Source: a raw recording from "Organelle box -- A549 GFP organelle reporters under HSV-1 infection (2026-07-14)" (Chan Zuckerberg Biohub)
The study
Live A549 human lung adenocarcinoma cells, each well carrying one GFP-tagged organelle marker, are left uninfected or infected with mCherry-tagged herpes simplex virus 1 (HSV-1) at MOI 3 and imaged every 3 h on a spinning-disk confocal.

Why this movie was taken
It is one of 18 uninfected control fields (wells A3, B3) for this marker, for comparison with 32 infected fields (wells C3, D3). It was not chosen for what it shows and may be uneventful. Top left: GFP, labelled ATG101 (autophagosome formation sites), but the name is doubtful: the archive's pattern matches EDC4 (P-bodies) on other plates, so two lines may have been swapped. Top right: label-free phase, one plane. Bottom left: viral mCherry channel, one plane; no virus was added here. Bottom right: Hoechst (DNA), one plane. 0.351 µm per pixel. Seven frames: 0, 3, 6, 9, 12, 15 and 18 h after virus was added to the infected wells. GFP is a maximum projection that may not span the cells' depth; the other panels can miss out-of-plane structures. Fluorescence is shown with gamma 0.7 and fixed contrast, and can saturate. Bleaching, drift and focus are uncorrected. Cells may move, divide or detach unseen between frames.

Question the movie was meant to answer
Without virus, how do the GFP marker's pattern and brightness, the cells and their nuclei look over 18 h, and what, if anything, changes?

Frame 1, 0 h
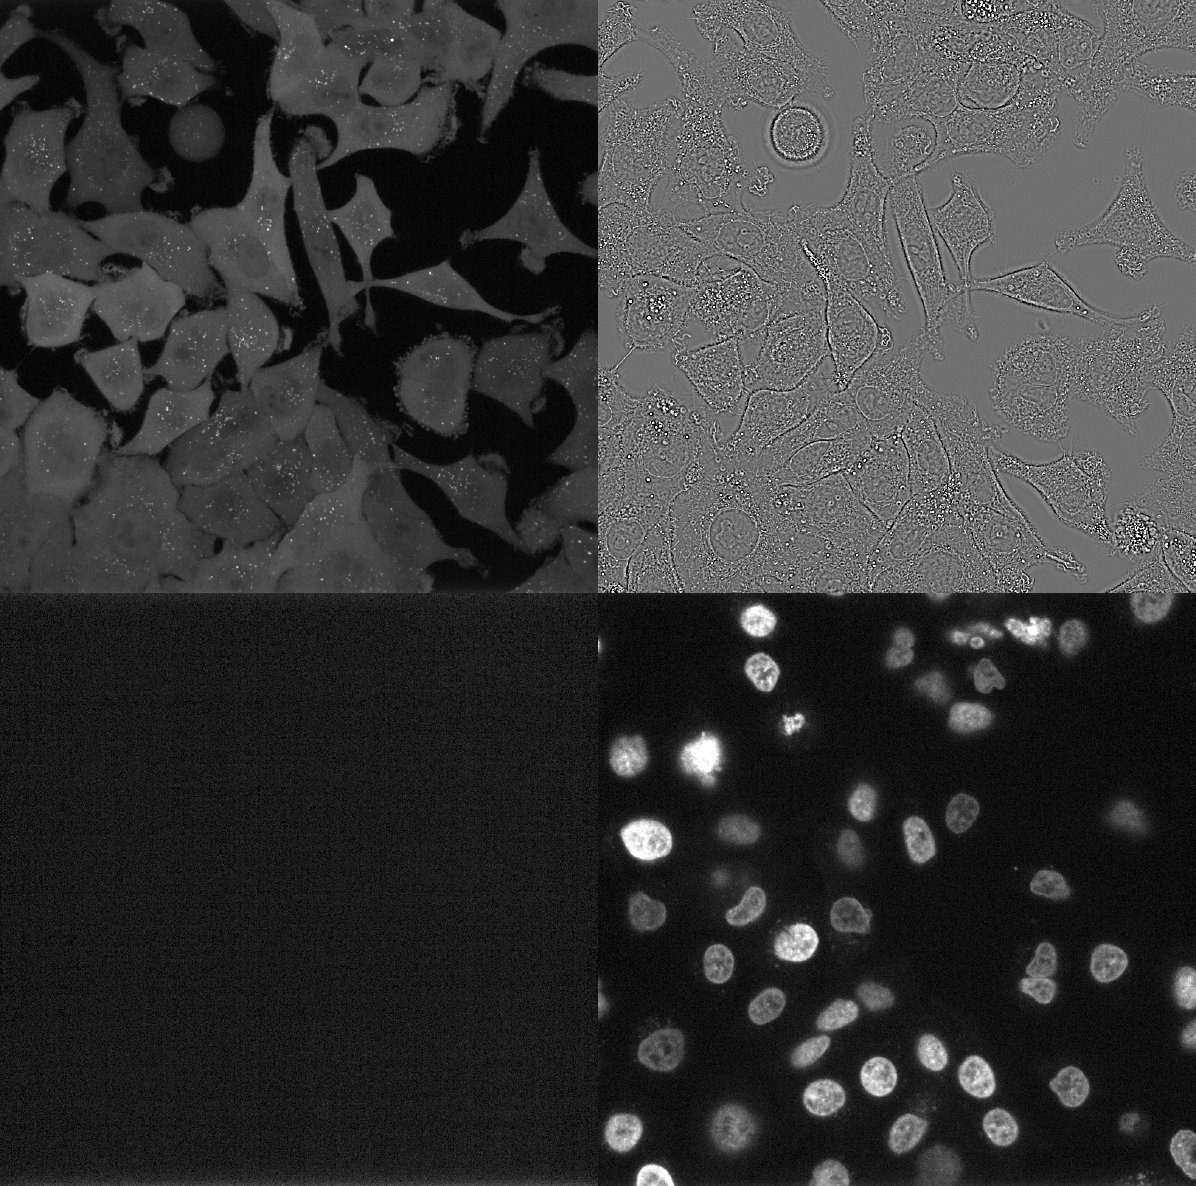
These are A549 lung carcinoma cells, an adherent epithelial line that spreads, migrates and divides, here without virus. The GFP protein divides between a diffuse cytoplasmic pool and small bright puncta, a few to dozens per cell. If it is ATG101, it belongs to the ULK1 complex, which gathers where autophagosomes begin and increases on starvation. If it is EDC4, the puncta are P-bodies, condensates holding mRNA-decapping factors and repressed mRNA. Both would look like scattered cytoplasmic dots, so this frame cannot settle the identity. The experiment asks how far this pattern drifts unaided, so that changes in infected wells can be credited to HSV-1.

At 0 h the cells form a subconfluent sheet covering about 70% of the field, and spindly or ruffle-edged cells border the open spaces. Diffuse GFP varies between cells, probably through expression level and thickness. The mCherry channel is empty, as expected. Most nuclei are smooth ovals with textured chromatin, and one ruffled island holds two close nuclei with a faint GFP seam between them, so it is probably a pair of recent daughters. A rounded cell has compact, clumped chromatin and only small, faint puncta, about a dozen, far dimmer than those of spread neighbours. It is probably in mitosis, when P-bodies are known to disassemble (PMC3534667) and autophagosome initiation is repressed (PMC7138195), though a dying cell is possible. Here the puncta are weak rather than absent. Fragmented DNA near the top edge suggests some background death before any virus could matter, whereas a very bright, ragged nucleus at the upper left is one intact, blebbed nucleus.

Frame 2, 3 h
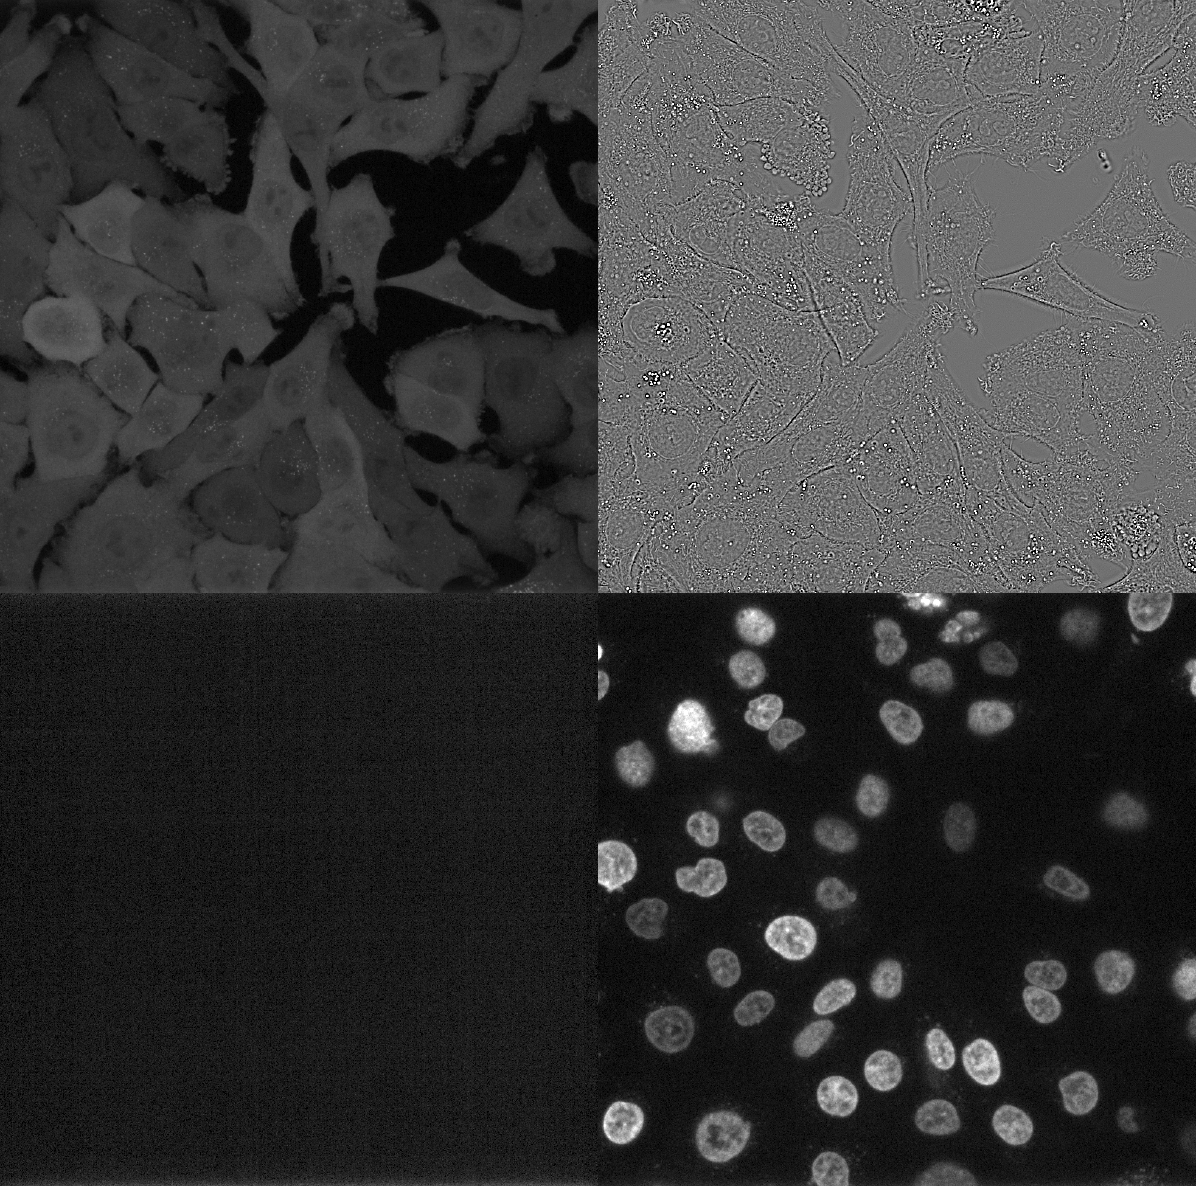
Without virus, the cells have spread from about 70% to 83% of the field, and the GFP puncta have dropped sharply while a diffuse cytoplasmic pool remains. Puncta per cell area fell about fourfold and the brightest class about tenfold, whereas the pool dimmed only by a fifth. That mismatch argues against simple bleaching, which would dim both alike, and the surviving puncta are as sharp as before, which argues against lost focus. Cell spreading could account for much of the pool's dimming here. The protein therefore probably dispersed, or its assemblies shrank. Three other uninfected fields, two of them in the second well, lose puncta in the same interval, so the cause is shared across the plate. One guess is that handling or a medium change at 0 h stressed the cells, and that P-bodies or autophagy sites have since subsided. Dispersal fits either marker, so identity stays open.

Where the rounded cell with compact chromatin sat, two nuclei now lie side by side within spread cytoplasm, favouring completed mitosis over death, though neighbours could have moved in. The two cells of the ruffled island are now separated by a clearer border. Fragmented, bright DNA persists near the top edge, consistent with background death, and the mCherry channel stays empty.

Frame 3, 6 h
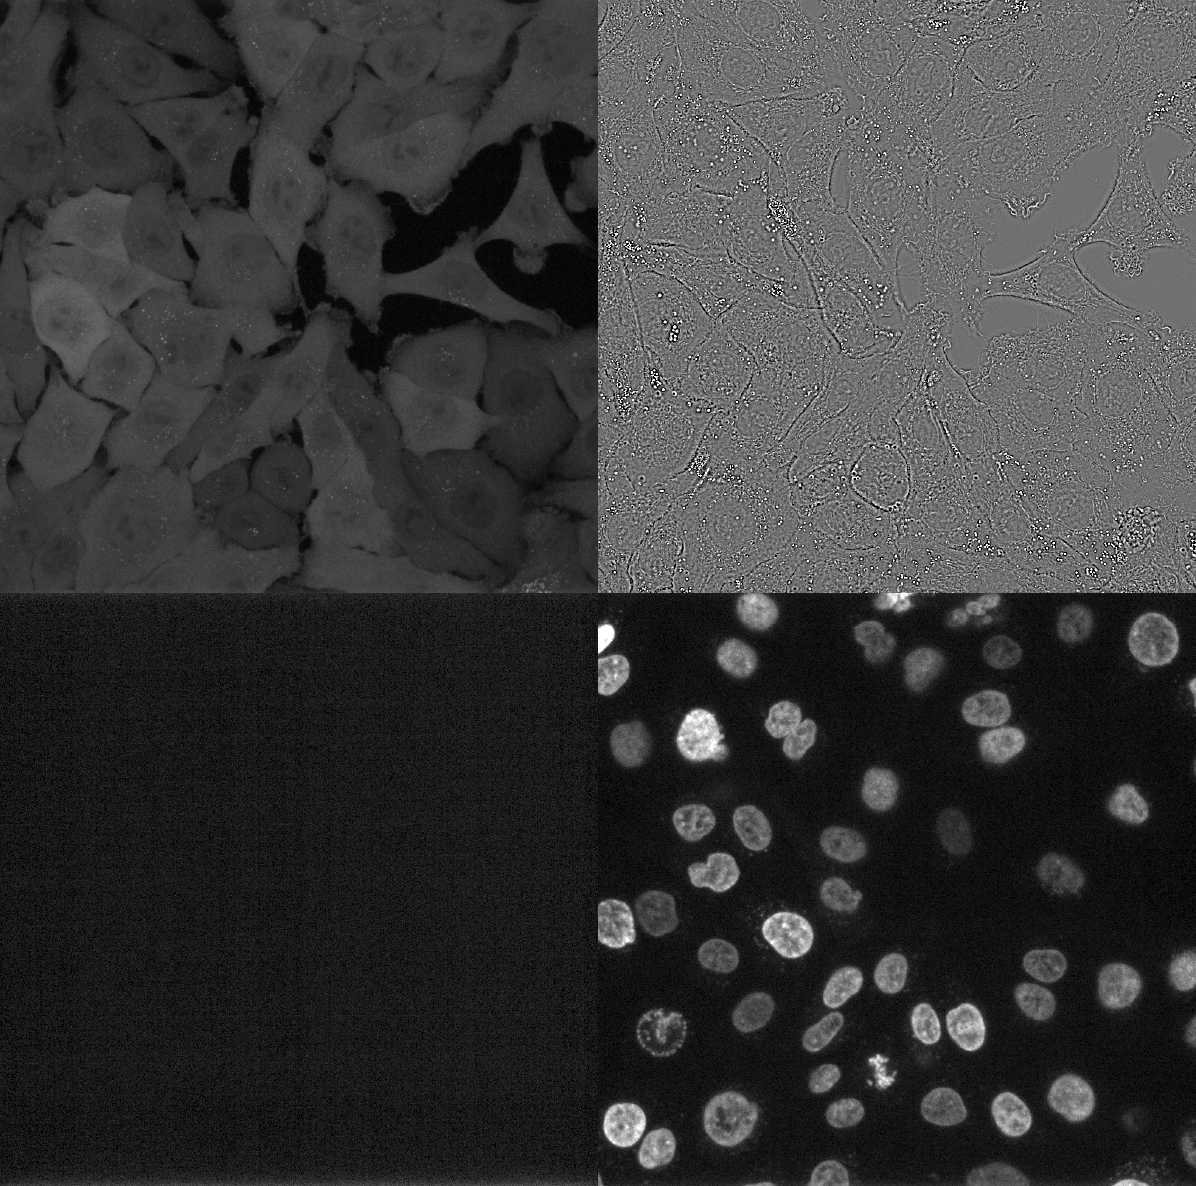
Two cells are now in mitosis and a third has just divided, so the uninfected culture is cycling. In one, chromatin that lay in a smooth nucleus with a ring around its nucleolus at 3 h has condensed into beads along the nuclear rim and a central clump, most likely prophase chromosomes attached to the envelope and nucleolus. Its cytoplasm has drawn in and its GFP looks slightly brighter, as thickening would produce. It still carries a cluster of small puncta. Nearby, a rounding cell holds a compact, irregular chromosome mass and no discernible nuclear outline, probably prometaphase or metaphase. It keeps a handful of distinct puncta, roughly half the number it had at 3 h. P-bodies marked by several components, EDC4 (Hedls) among them, disperse in mitosis in U2OS cells (PMC3534667), and autophagosome initiation is also repressed then (PMC7138195), so complete dissolution under either name is not what this cell shows. Beside it, one weakly GFP-positive cell with a large nucleus has been replaced by two touching cells with small nuclei, probably its daughters.

Elsewhere, sparse puncta persist without further loss, so the early dispersal did not continue, and the diffuse pool is steady. Cells have spread and migrated further into the gaps, now covering about 90% of the field, and the brightest rounded GFP cell has flattened into an angular shape. Fragmented nuclei remain at the edge, consistent with limited apoptosis, and viral mCherry is still absent.

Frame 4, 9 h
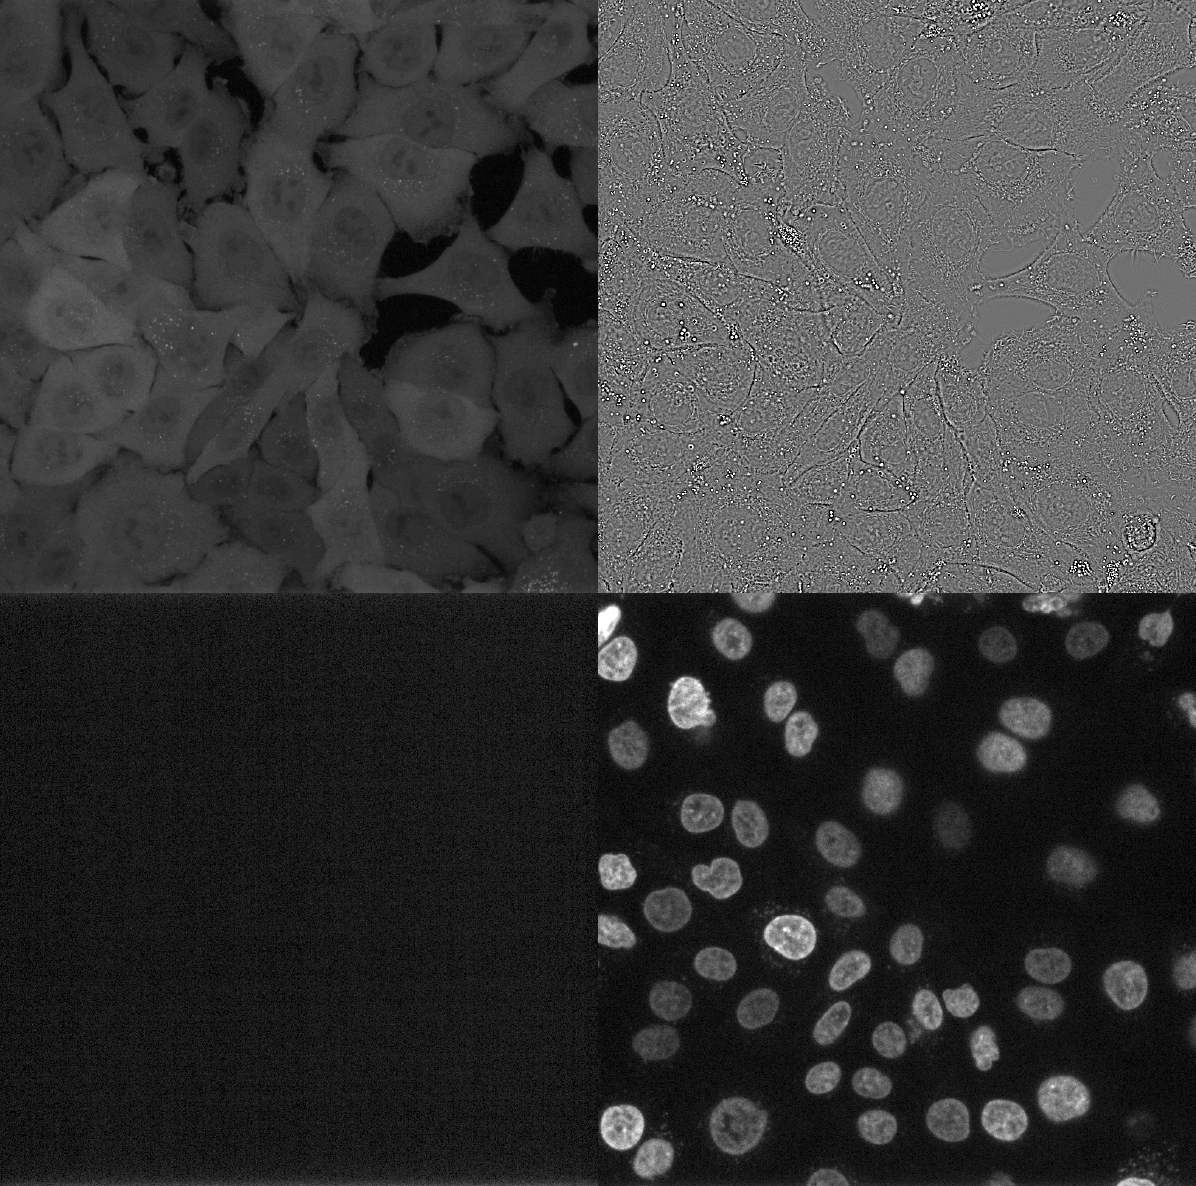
Both mitotic cells have apparently finished dividing within 3 h, so uninfected A549 cells are completing mitosis normally. Where the prophase cell lay, two smooth, decondensed nuclei now sit in adjoining spread cells, each dimmer than its non-mitotic neighbours, as expected when DNA is split between daughters that then flatten. This supports the prophase reading. The compact chromosome mass is likewise replaced by a close pair of small nuclei. A third cell probably divided entirely between frames: one large, bright interphase nucleus has given way to two smaller, lobed ones, a shape common soon after the envelope re-forms. A similar change at the left field edge is less certain, since a neighbour could have moved in.

The new daughters of the prophase cell contain a few GFP puncta, but whether these persisted or re-formed is unknown. Elsewhere puncta remain sparse and neither their density nor the diffuse pool has changed appreciably since 6 h, so bleaching is not visibly eroding the signal. Division and migration are narrowing the gaps, and viral mCherry remains absent.

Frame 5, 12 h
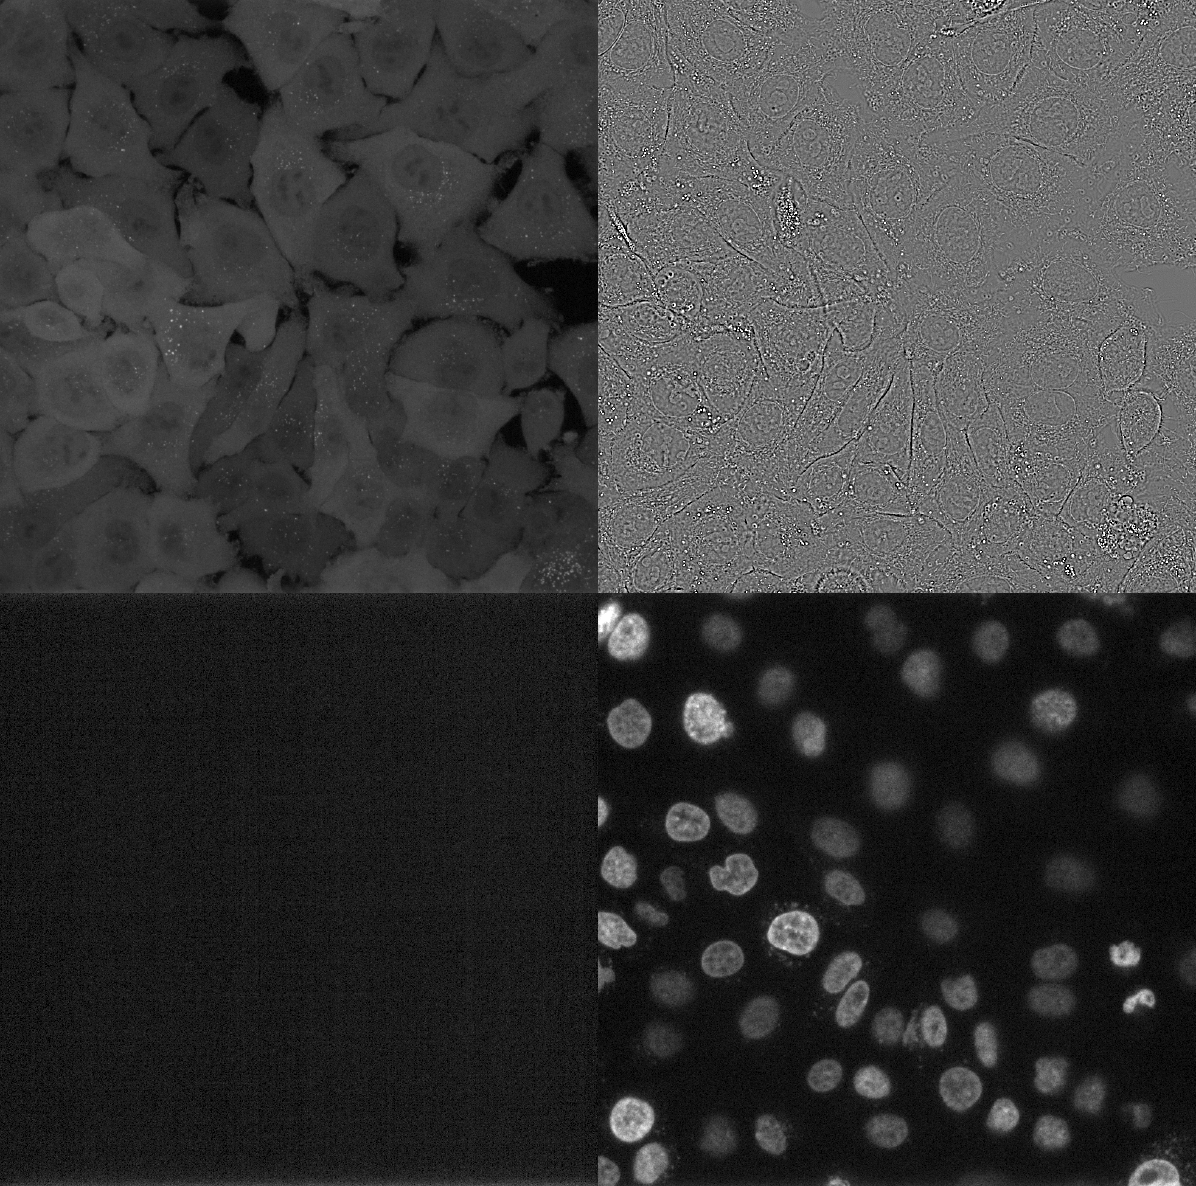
Division continues in the uninfected culture: at least three cells, probably five, completed mitosis unseen between frames. Beside the right-hand gap, one large nucleus has given way to two compact, lobed ones in small, still-contracted cells, with new cell-free space around them. Mitotic rounding probably pulled the parent off its neighbours, and the daughters have yet to respread. A bright GFP cell has likewise become two small rounded cells with folded nuclei, and a broad cell at the lower left has become two flatter, already spread ones, so it probably divided earlier. Two more parents probably account for the new small nuclei at the lower right. Three to five divisions among roughly 60 nuclei in 3 h would correspond to a doubling time of about 25 to 40 h, though one interval is too short to fix a rate.

The small rounded daughters hold few puncta: one of each pair looks nearly smooth and its sister shows a few, which fits a partial loss through mitosis, though their thick cytoplasm may hide dots. Across interphase cells the puncta are more numerous, by nearly half per cell area, so their early loss is at least partly reversible. The three other control fields also have high counts at this time, so the cause is probably shared, whether culture conditions or the imaged depth. Spreading cells have nearly closed the central gap, and viral mCherry remains absent. Blurred upper-right nuclei reflect focus, not DNA loss.

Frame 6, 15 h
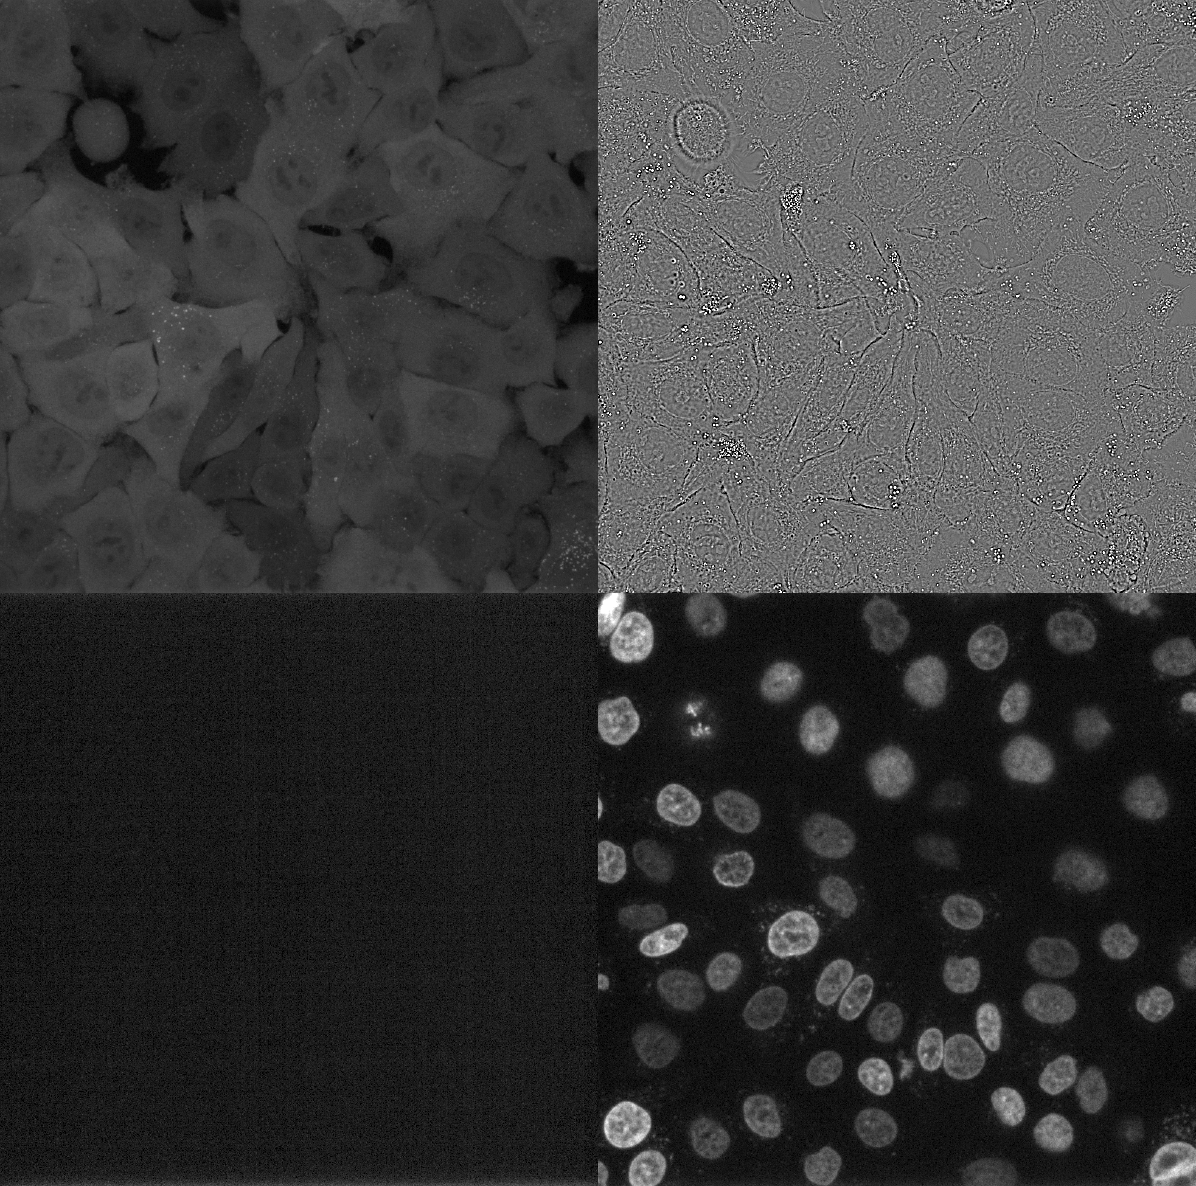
Division continues in the uninfected culture, and one cell has rounded up and pulled away from its neighbours at the upper left. Its large, coarsely textured nucleus has become two loose clusters of condensed chromatin, most likely chromosomes in mitosis. Its smooth, unblebbed outline argues against apoptosis, but one optical plane cannot give the stage or show whether segregation is normal. At 12 h this cell had bright GFP puncta. Now it keeps only about half as many, all small and faint, so the assemblies have shrunk or partly dispersed without disappearing, though rounding could blur some into thicker cytoplasm. At the left-centre, a formerly indented nucleus has rounded up with chromatin condensed along its rim, probably early prophase.

Two other cells probably divided unseen: one at the upper right and one near the centre each gave way to a pair of smaller cells. The contracted daughters from 12 h have respread, their lobed nuclei have become larger and smoother as expected in early G1, and the right-hand gap is narrowing.

Interphase puncta have fallen back by about a third from 12 h to the sparse level seen earlier, so the rise then was brief, while the diffuse pool is unchanged. Viral mCherry is absent. Upper-right nuclei are generally sharper, supporting the earlier focus explanation.

